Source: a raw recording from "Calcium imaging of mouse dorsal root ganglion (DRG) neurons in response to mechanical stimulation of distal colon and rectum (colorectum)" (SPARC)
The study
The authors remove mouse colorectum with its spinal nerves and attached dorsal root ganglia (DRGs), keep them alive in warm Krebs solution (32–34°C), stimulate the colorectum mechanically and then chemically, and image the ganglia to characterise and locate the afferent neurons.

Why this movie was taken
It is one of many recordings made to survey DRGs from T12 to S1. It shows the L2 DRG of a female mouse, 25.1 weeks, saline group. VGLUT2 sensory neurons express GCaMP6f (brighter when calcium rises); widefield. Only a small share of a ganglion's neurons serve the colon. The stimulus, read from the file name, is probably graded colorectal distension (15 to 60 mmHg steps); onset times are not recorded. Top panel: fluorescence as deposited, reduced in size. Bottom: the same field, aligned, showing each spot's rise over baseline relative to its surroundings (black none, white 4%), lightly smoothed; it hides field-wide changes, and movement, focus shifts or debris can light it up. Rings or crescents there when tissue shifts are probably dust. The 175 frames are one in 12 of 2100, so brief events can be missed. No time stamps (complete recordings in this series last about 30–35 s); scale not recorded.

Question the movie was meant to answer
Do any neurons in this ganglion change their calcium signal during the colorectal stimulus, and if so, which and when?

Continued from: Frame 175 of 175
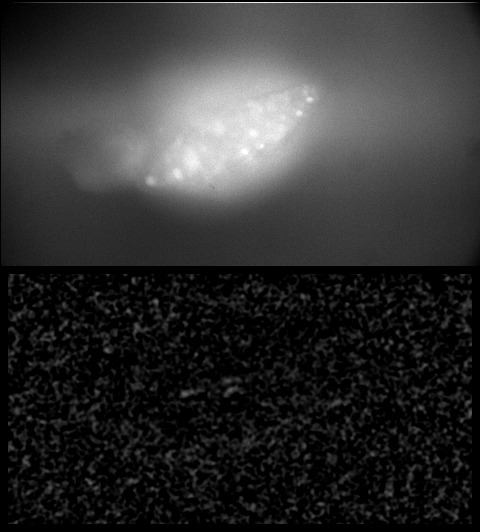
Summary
The L2 ganglion's VGLUT2 neurons send axons to many targets. L2 lies at the edge of the colon's supply: other work finds colonic neurons chiefly at T10–L1 and none at L3–L4 [PMC12401814]. Stretching the gut wall makes colonic endings fire; spikes reaching the soma open calcium channels, and GCaMP6f brightens the whole cell body. I saw no repeated response of this kind. Times assume a recording of 30–35 s.

The neurons stayed essentially at rest while the ganglion moved in steps. It lay still to frame 24, jumped, drifted, and was then thrown back near frames 58 (about 11 s), 90 (17 s) and 122 (23 s). After each return it held for about 24 frames (4–5 s), at an offset that grew each time; the holds were separated by excursions of about 8 frames in the other direction. The last hold ended at frames 146–150, and no further jump followed. Dust showed as arcs that bowed one way in the excursions and the opposite way in the later holds. This timing matches an L5 recording of the series named as distension, and four 5 s pressure steps in earlier work [PMC6513768]. The movement is therefore probably the gut's stretch carried along the nerve. The bright marginal somata kept a steady glow.

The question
No visible neuron changed its calcium with the presumed steps, which probably began near frames 25 (least certain), 58, 90 and 122. A soma-sized rise of about 1% at each of these would have been detectable. In an L6 recording of the series, one neuron filled at the start of each of four steps with the same spacing, so such responses do show in this kind of movie. The one candidate for firing is a small round spot near frame 80. It rose about 1% within one frame and faded over half a second, late in a hold, and did not recur with the steps, so I cannot call it a colonic afferent. Sparse spikes, deep cells, brief events between sampled frames and weak responses beneath arcs could be missed. Silence in one focal plane does not prove that L2 lacks colonic afferents.

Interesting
1. The ganglion's position seems to record the distension. I am sure of the steps and their 32-frame spacing, fairly confident of the cause, and unsure why the first jump goes the other way. Record pressure with the images, and repeat with the nerve slackened. Colonic contraction is unlikely for such square steps, and earlier work kept nifedipine in the bath [PMC6513768].

2. Repeated displacement of the ganglion evokes no step-locked calcium rise, although DRG neurons can be mechanosensitive in other work. The strain may be too small, at about half a small soma's width. Confidence is low; displace the ganglion by known amounts, then apply potassium to confirm that the cells can respond.

3. The spot near frame 80 may be one neuron firing a few spikes on its own. Its shape and time course fit, but it is single and small. The full recording has 12 times as many frames and would show whether it rises and decays as GCaMP6f should.

4. A few marginal somata glow steadily and brightly. They could express more GCaMP6f, sit in better focus, or hold high resting calcium from injury. Most vary by under 1%; one at the ganglion's end changes by about 2% in step with the displacement, so movement is likelier than calcium. Test with a calcium-independent reference fluorophore, a viability dye and nerve stimulation.

